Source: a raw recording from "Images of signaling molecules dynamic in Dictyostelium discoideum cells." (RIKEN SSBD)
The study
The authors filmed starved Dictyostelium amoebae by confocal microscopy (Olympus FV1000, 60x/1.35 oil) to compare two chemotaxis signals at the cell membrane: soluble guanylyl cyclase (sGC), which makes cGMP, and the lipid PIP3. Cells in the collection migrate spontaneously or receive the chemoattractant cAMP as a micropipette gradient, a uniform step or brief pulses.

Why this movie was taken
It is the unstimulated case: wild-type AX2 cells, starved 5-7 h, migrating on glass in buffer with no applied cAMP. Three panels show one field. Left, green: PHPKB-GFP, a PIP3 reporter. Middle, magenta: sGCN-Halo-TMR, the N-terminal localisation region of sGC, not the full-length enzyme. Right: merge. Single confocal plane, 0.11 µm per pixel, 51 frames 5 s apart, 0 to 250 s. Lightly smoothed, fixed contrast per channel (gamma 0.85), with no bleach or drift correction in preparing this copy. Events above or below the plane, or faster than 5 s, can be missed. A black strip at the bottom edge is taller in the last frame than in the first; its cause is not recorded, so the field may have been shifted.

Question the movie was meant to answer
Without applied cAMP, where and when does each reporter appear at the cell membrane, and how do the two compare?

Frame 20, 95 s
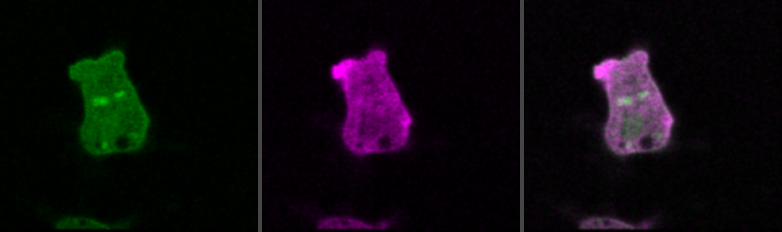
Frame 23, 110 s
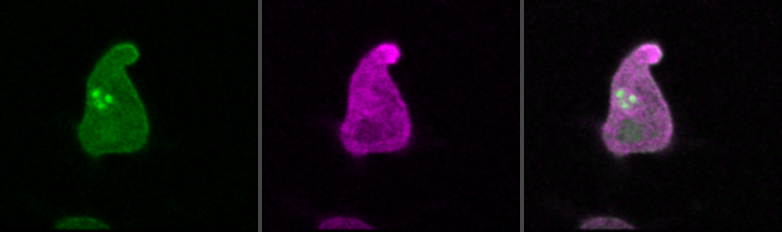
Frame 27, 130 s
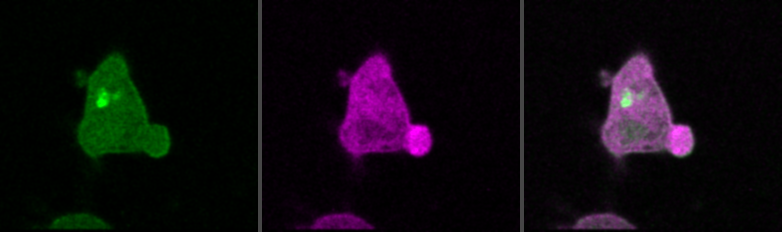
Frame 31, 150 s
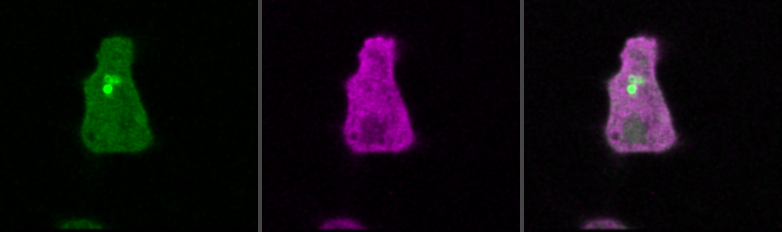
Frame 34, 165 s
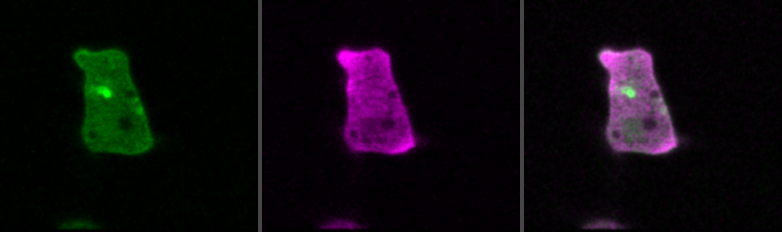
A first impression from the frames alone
Distant sGCN patches tend to switch on and off together, separated by quiet moments with almost no cortical sGCN. Seen: sGCN is raised at two well-separated sites in the same frames at 90-95, 105, 130-140, 165 and 210-215 s. Both members of a pair then dim within about one or two frames: the apical bump and basal corner by 100 s, the apical knob and basal corner between 165 and 170 s, the flank arm and basal lobe by 150 s, and the apical knob and basal lobe at 215-220 s. In between (near 85, 100, 155, 170 and 235 s) sGCN is almost evenly cytosolic. The pairing is imperfect: at 110 s the corner goes dark while the hook brightens. Known: models with one winning front have protrusions suppress each other, so paired loss is not the simplest expectation. Inference: a cell-wide variable, such as a global Ras/actin excitability cycle, membrane tension or a shared inhibitor, may gate cortical sGCN sites together. Focus change is an alternative, but no focus change is evident at 165-170 or 215-220 s.

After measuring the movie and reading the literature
Paired sGC patches: synchrony not shown beyond chance
In one crawling amoeba, patches of a cGMP-enzyme reporter light up at two far-apart places at once in 9 of 51 frames, close to the 7.6 expected by coincidence, and most of the apparent synchrony comes from comparing both with the same fluctuating cell-interior brightness, although a weak tendency to fade together is not excluded.

What goes against my reading comes first: joint loss of distant patches exceeds chance in 2 of 9 block-shift tests in this cell and 2 of 6 in a second cell, whose co-occupancy is also high. Weak coupling is not excluded. What cannot be run here is a test in many unstimulated cells, in full 3D, or with tension changed.

Soluble guanylyl cyclase gathers at the cell edge where actin protrusions form. The question is whether patches at opposite ends are gated together. Paired patches are really there at 95, 105, 135-140, 165 and 215 s. Some described details are not: nothing passes threshold at 210 s, the apical patch persists at 170 s, and 85 s is not quiet. Large apical-only patches at 60-85, 110 and 175-190 s were left out.

The apical half is active in 39 of 51 frames, so nearly every basal patch finds a partner: 9 shared frames against 7.6 expected, p 0.29. An active apical site loses a fifth of its contrast within 10 s in 38% of cases, so fading within one or two frames of its partner is unremarkable.

Changes in edge/cytosol ratio at the two ends correlate at 0.65-0.68. But both are divided by a cytosol that dims when sGCN is at the edge. Unsynchronised edge signals sharing that denominator give 0.55-0.57 (p 0.085-0.17), and subtraction behaves alike (p 0.06-0.19). With cytosol removed statistically r is 0.08-0.15 (p 0.17-0.30). Matched joint-loss tests on the two halves are negative in 18 of 18; joint onset passes in 2 of 18. The dimming also accompanies solitary apical patches; depletion by binding is inferred, not tested.

Elsewhere, the bright gradient cell passes 0 of 18 block tests, and the latrunculin cell shows no joint loss. The dim gradient cell is mixed. Real synchrony is detectable: injected pulses are found and cAMP pulses raise sGCN all round two of five cells. Power is only 61% for moderate transients, though.

The raw data could contribute. A single plane at 5 s misses lobes above or below it; 27 of 51 frames have clipped pixels; fixed display contrast makes patches stand out when the interior dims. The examples were also chosen by eye for being paired.

The nearest opened paper reports loosely coupled actin oscillators in wild-type cells (PMC4758609); about 4000 tracked pseudopods stopped independently (PMC7725310). The source paper could not be read. For this one cell, a tension or inhibitor gate is neither needed nor tested.

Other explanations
1. Weak genuine cell-wide coupling, chiefly at loss. For: joint loss passes in 2 of 9 block tests in this cell and 2 of 6 in the dim gradient cell; small positive residual r. Against: 0 of 18 matched halves tests, p 0.17-0.30 after cytosol correction, absent in the bright gradient cell and the latrunculin cell; many thresholds tried without correction. About 0.18.
2. Strong cell-wide gate (tension or shared inhibitor). Against: long apical-only episodes at 60-85 and 175-190 s; 94% power at 0.5x. About 0.02.
3. Focus or laser change as main cause. Against: the neighbour is steady at 85-110 s, total cell sGCN does not dip at 165 s, PHPKB halves do not correlate (r -0.18). A single plane can still hide or shift lobes, especially at 145-150 and 220-235 s. About 0.03.
4. An unseen external cAMP pulse. It should raise sGCN all round, as in two cells of; here patches are local. About 0.02.

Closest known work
Nearest: PMC4758609 (opened): wild-type cortical actin oscillators are weakly coupled with phases 'loosely correlated', and strongly synchronised after acute Gβ removal. Same: co-timing of distant cortical sites in Dictyostelium. Differs: actin foci, many cells, phase analysis, no sGC. Left as new: only that sGC patches might share this, which is not established here.
PMC7725310 (opened): about 4000 pseudopods in four species; a pseudopod lowers the start rate of a second about 3.5-fold, STOP is independent of other pseudopods, near-simultaneous stops occur occasionally. Differs: shape, not sGC.
PMC3310873 (opened): excitable cortex with global inhibition of new pseudopods; cGMP named in that context.
PMC10933043 (opened): sGC as a separate excitable system.
PMC3127810 (opened): RasGTP patches correlate with protrusions.
PMC7465517 (opened): cGMP as a rapidly diffusing global signal.
PMC13012077 (opened): multiple pseudopods rare.

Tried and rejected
Wide-mask kymograph: halo lowers values; replaced. Whole-perimeter ratio correlation (far r 0.43, p 0.002) fell to 0.03 (p 0.23) with a fixed denominator. Sector counts with each sector shifted singly break up wide patches; replaced by a block null with cytosol left in place, after which most excess vanished but 2 of 9 joint-loss tests remained. Cytosol dips as a whole-cell recruitment measure: rho -0.41 with apical and -0.16 with basal ratio excess, -0.17 and +0.15 with absolute excess; uninformative. My first draft said most frames were unsaturated; the count is 27 of 51 with some saturated pixels. No multiple-test correction was applied.

